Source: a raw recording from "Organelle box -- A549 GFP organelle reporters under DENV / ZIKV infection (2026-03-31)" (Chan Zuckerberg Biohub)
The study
Live A549 human lung adenocarcinoma cells, each well carrying one GFP-tagged organelle marker, were imaged in 3D every 6 h on a spinning-disk confocal under four conditions: two uninfected replicate wells, Dengue virus and Zika virus. The collection allows organelles and cell shape to be compared with and without infection.

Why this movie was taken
It is one uninfected control field (well B1) among the SEC61B recordings, and was not chosen for what it shows. Left panel: GFP-tagged SEC61B, a marker for endoplasmic reticulum. Right panel: label-free phase of the same field, one plane, reconstructed from brightfield. Scale 0.352 µm per pixel. There are only 4 frames, at 0, 6, 12 and 18 h after the first frame; no virus was added to this well. GFP is a maximum projection that may not span the cells' whole depth, shown at reduced size with gamma 0.7 and fixed contrast; the brightest parts can saturate. Bleaching, drift and focus are not corrected. Cells can move, divide or detach unseen between frames. Predicted nucleus and membrane channels are not shown.

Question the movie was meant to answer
Without virus, how do the number, arrangement and shape of the cells, and the distribution and brightness of the SEC61B signal, compare across the four time points?

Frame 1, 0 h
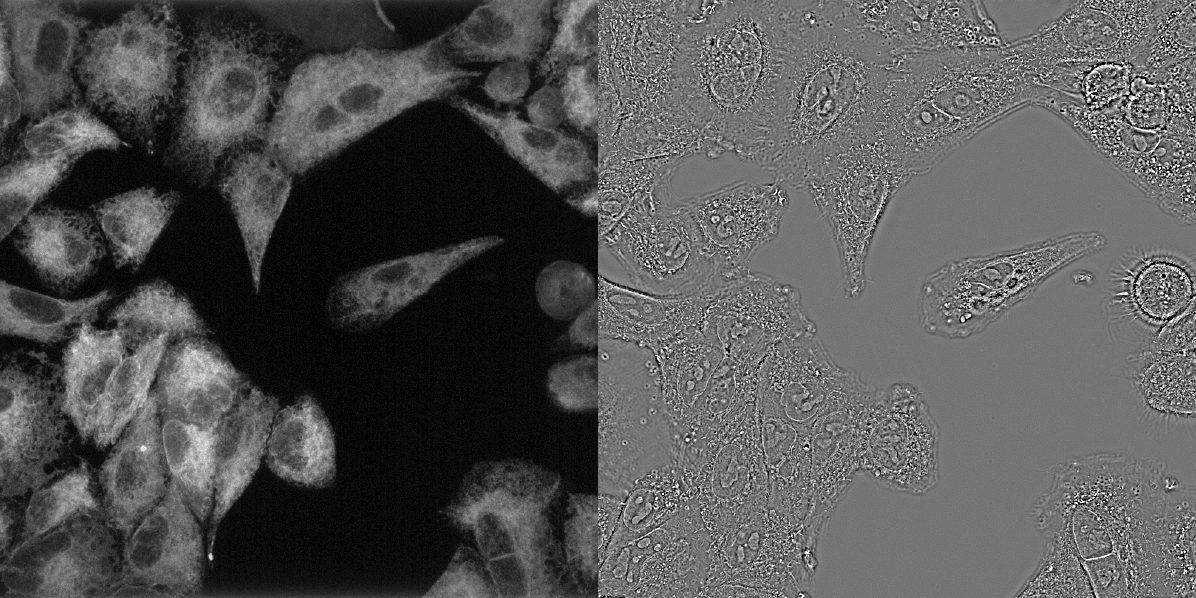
These A549 cells, an epithelial-derived lung carcinoma line, carry GFP on SEC61B, a tail-anchored subunit of the Sec61 channel through which new secretory and membrane proteins enter the ER. The marker therefore reports the ER membrane, including the nuclear envelope continuous with it. Dengue and Zika viruses are known to rebuild this membrane into replication compartments, so this uninfected well shows how far growth, movement and division alone alter it.

The culture is subconfluent: cells sit in contacting islands around bare substrate. The ER is densest around the nuclei, which stand out as dark ovals, and loosens into a lacy network in thin margins, as expected where sheets give way to tubules. SEC61B signal differs between neighbours, probably through both expression level and cell thickness. Cells facing the gap are polarised. The isolated one has a broad end with sparse ER and a narrow tail, suggesting migration broad end first, though one frame cannot show direction. A large cell at the gap's upper border appears to hold two nuclei, perhaps after failed cytokinesis.

Near the opposite edge, one cell has rounded up while fine fibres still tether it to the substrate. This probably marks mitotic entry, but early detachment would look similar; two more rounded cells lie above it.

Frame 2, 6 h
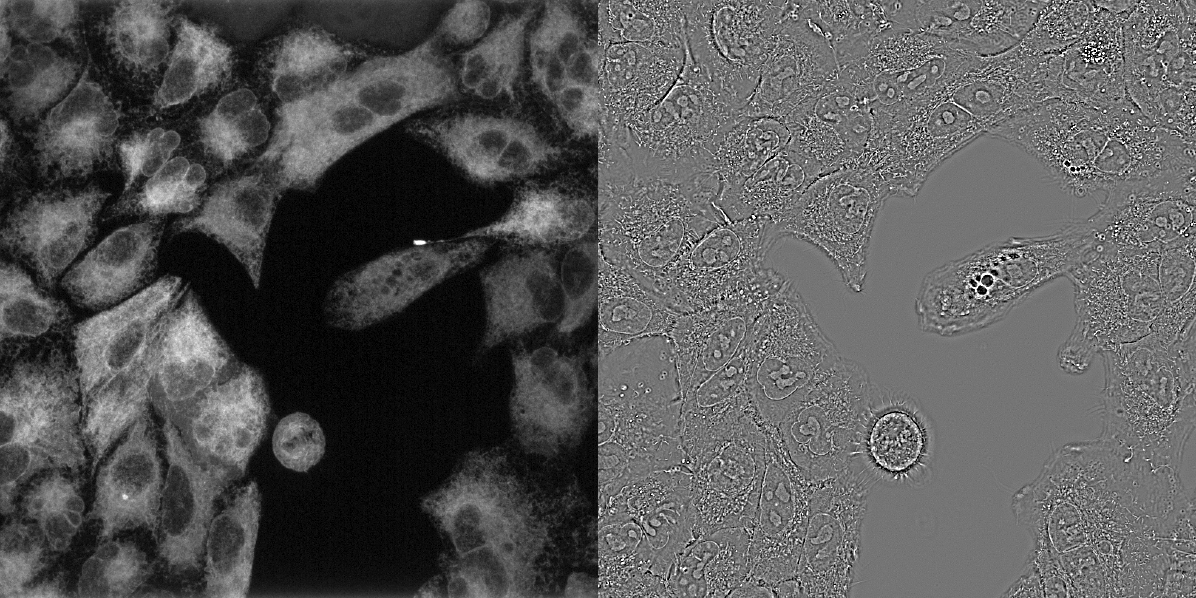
The island is still dividing and spreading without virus; bare substrate falls from about a quarter of the field to about a sixth. A cell at its free edge, flat with a clear nucleus at 0 h, has probably entered mitosis: a cell in the same place is now round and held by radial fibres. Its ER has lost the nuclear outline, and the SEC61B signal surrounds a dark central band, as in other cells, where the metaphase spindle lies in a membrane-free zone (PMC9066052). The rounded cells seen earlier across the gap, the large one and the smaller two, have given way to flat cells, which favours division over death, though it went unseen.

Neighbours there have spread into the gap, and the isolated cell now touches one. Its broad end has barely moved, so migration is not supported. The small ER-excluding vesicles it already held have become larger and more prominent, perhaps as vacuoles or lipid droplets. The binucleate cell remains binucleate. Several other cells have lobed or multiple nuclei with dense ER in the concavity; two such compact neighbours lie side by side, perhaps recent sisters. These forms therefore occur without infection. SEC61B otherwise remains a perinuclear-to-peripheral network of broadly similar brightness.

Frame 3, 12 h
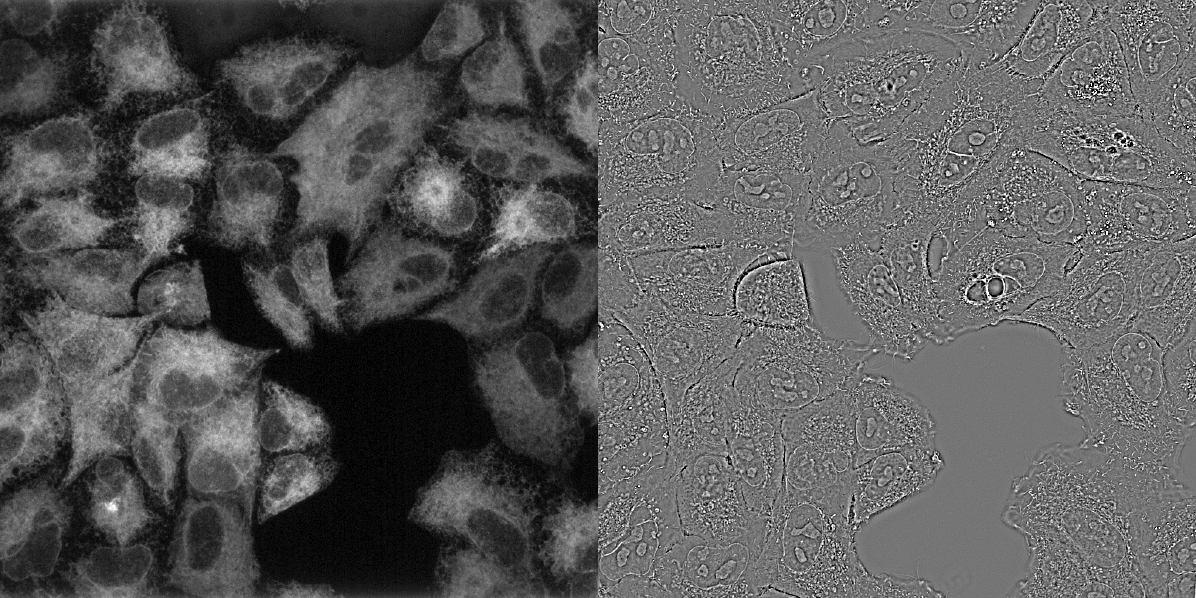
The island has closed much of the gap by division and spreading together; bare substrate is now about a twelfth of the field. The rounded edge cell has evidently finished mitosis: two small adjoining cells occupy its place, flattened and with nuclear outlines, so ER and nuclear envelope have reassembled in both. This strengthens the mitotic reading, although anaphase went unseen. Beside the cleft, another cell has drawn up into a dome with no clear nuclear outline and ER clumped at its centre, perhaps entering or leaving division.

The binucleate cell has broadened into the open space, with two nuclei still visible. Two narrow cells lie side by side below it; they could be daughters of the pointed edge cell or neighbours that moved in while it withdrew. The formerly isolated cell has flattened and joined the sheet almost in place, so neighbours mainly came to it. It now has fewer, larger ER-excluding vesicles beside its nucleus, which suggests fusion.

Two bright neighbours of that cell show dense ER around a small hollow beside the nucleus, perhaps the centrosome–Golgi region. The two lobed-nucleus neighbours, if correctly followed, now have smoother nuclei, so lobing may be transient. Elsewhere SEC61B keeps its perinuclear-to-peripheral gradient.

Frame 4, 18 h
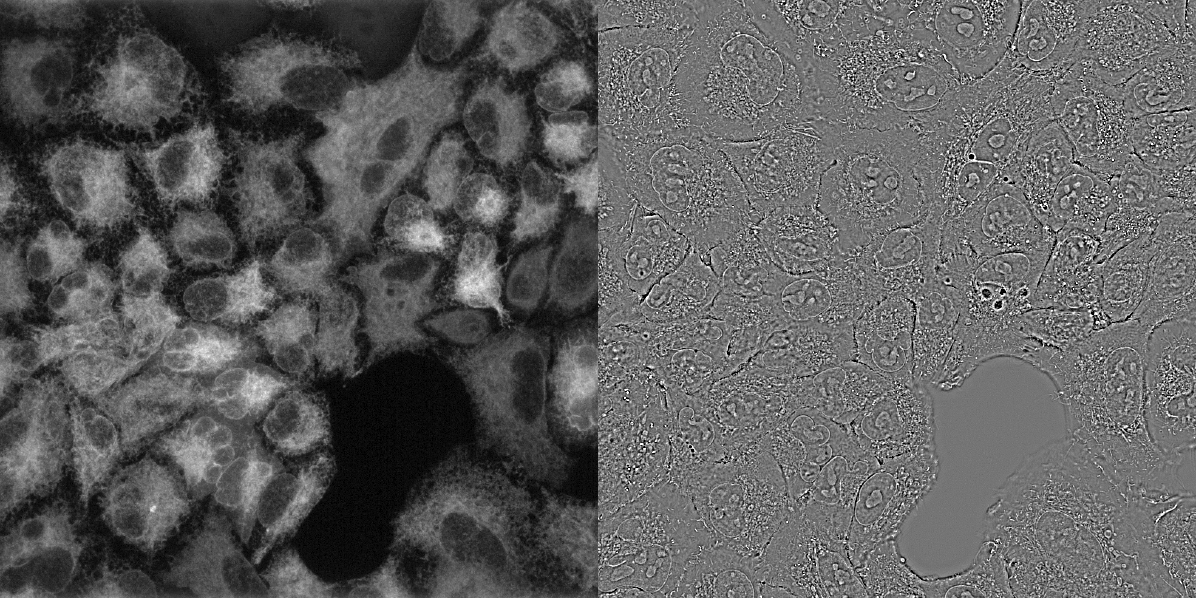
The sheet has become denser and bare substrate halves again, to about 4% of the field: the cleft has closed, the large cell at the gap's far corner has spread, and the remaining upper edge is a smooth concave arc, perhaps under actomyosin tension. On the island side of the gap, and around the vesicle-bearing cell, small compact cells occupy ground held by fewer, broader cells at 12 h. Division is the likeliest source, although cells may also have moved in.

Many of these cells have lobed or multiple nuclei, with SEC61B densest on one side, often in the nuclear concavity, the arrangement already seen in single cells and pairs at 6 h. This pattern suggests ER gathered around the centrosome, while lobing may follow recent or imperfect mitosis; crowding or imaging stress could contribute. The binucleate cell still has two nuclei, so it has not visibly divided. The vesicle-bearing cell now has several smaller vesicles, which weakens the fusion idea.

Overall, without virus, visible cells rose from roughly 40 to nearly 60 over 18 h and became more compact. SEC61B kept its perinuclear-to-peripheral network, with juxtanuclear patches that were present throughout and now sit in more compact cells, where thickness may contribute.

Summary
In these A549 cells, SEC61B marks one continuous membrane system, the ER and nuclear envelope, which each cell reshapes as it spreads, rounds up and divides. At 0 h, islands of spread cells bordered bare substrate, with ER dense around nuclei and lacy toward thin margins. By 6 h, neighbours had advanced into the gap. A free-edge cell had rounded, held by fibres, and its ER had lost the nuclear outline and surrounded a dark central band, consistent with metaphase. By 12 h, two small flat cells with nuclear outlines occupied its place, so the ER and envelope had probably been rebuilt in daughters. The once-isolated cell joined the sheet nearly in place, carrying vesicles, present from 0 h, that exclude ER. By 18 h, the cleft had closed and compact cells crowded beside a smaller, smooth-edged gap, many with dense ER on one side of the nucleus, as some cells had shown from the start. Division and spreading together explain this best, although intermediate steps went unseen.

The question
The movie answers this partly. Visible cells rose from roughly 40 to nearly 60 (approximate counts, edge cells included) and packed more tightly, while bare substrate fell from about 25% to 17%, 8% and 4% of the field. Shape shifted from spread or pointed edge cells (0 h) toward compact cells (18 h), with clear rounding at 0 and 6 h and one domed cell at 12 h. SEC61B kept its perinuclear-to-peripheral network in all four frames; brighter juxtanuclear patches were also present in all four, in more cells at 18 h. Neighbouring cells differed in brightness throughout, and brightness over cell-covered area stayed within about 10% with no steady trend; thickness, projection and bleaching prevent a firm comparison of expression. Six-hour gaps and a single field leave division and immigration rates unresolved.

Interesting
First, many cells at 6 and 18 h combine lobed or multiple nuclei with dense ER in the nuclear concavity. Centrosomal microtubules may gather ER there, recent mitosis may leave the nucleus lobed, or these cells may simply be thicker. I am confident of the pattern, not its cause; centrosome and microtubule labelling with full-depth 3D ER measurements would test it. It matters as a control because flaviviruses also concentrate ER beside the nucleus (PMC10754076). Two other uninfected fields show the same diffuse patches, whereas one Dengue and one Zika field developed compact, near-saturated ER aggregates in many cells by 12 to 18 h, so compactness may separate the two better than position; no channel reports which cells were infected.

Second, a bright SEC61B focus appears in the lower-left group in all four frames, possibly in one cell or its descendants, about 3–4 µm² except for a brief enlargement to about 12 µm² at 12 h. It might be stacked ER, which weakly dimerising GFP tags were reported to induce, although calnexin with a monomeric tag stacks ER too (PMC2737311), or marker in a lysosome. Identity is uncertain; frequent imaging, a monomeric tag, a lysosome dye and correlative electron microscopy would help.

Third, the large binucleate cell remained binucleate for 18 h and spread while an edge cell across the gap apparently divided. It may be arrested after failed cytokinesis, which in A549 cells can activate p53 and p21 through the PIDDosome (PMC5287111), or merely be cycling slowly. Confidence is moderate; FUCCI and p21 reporters with longer tracking would distinguish these.

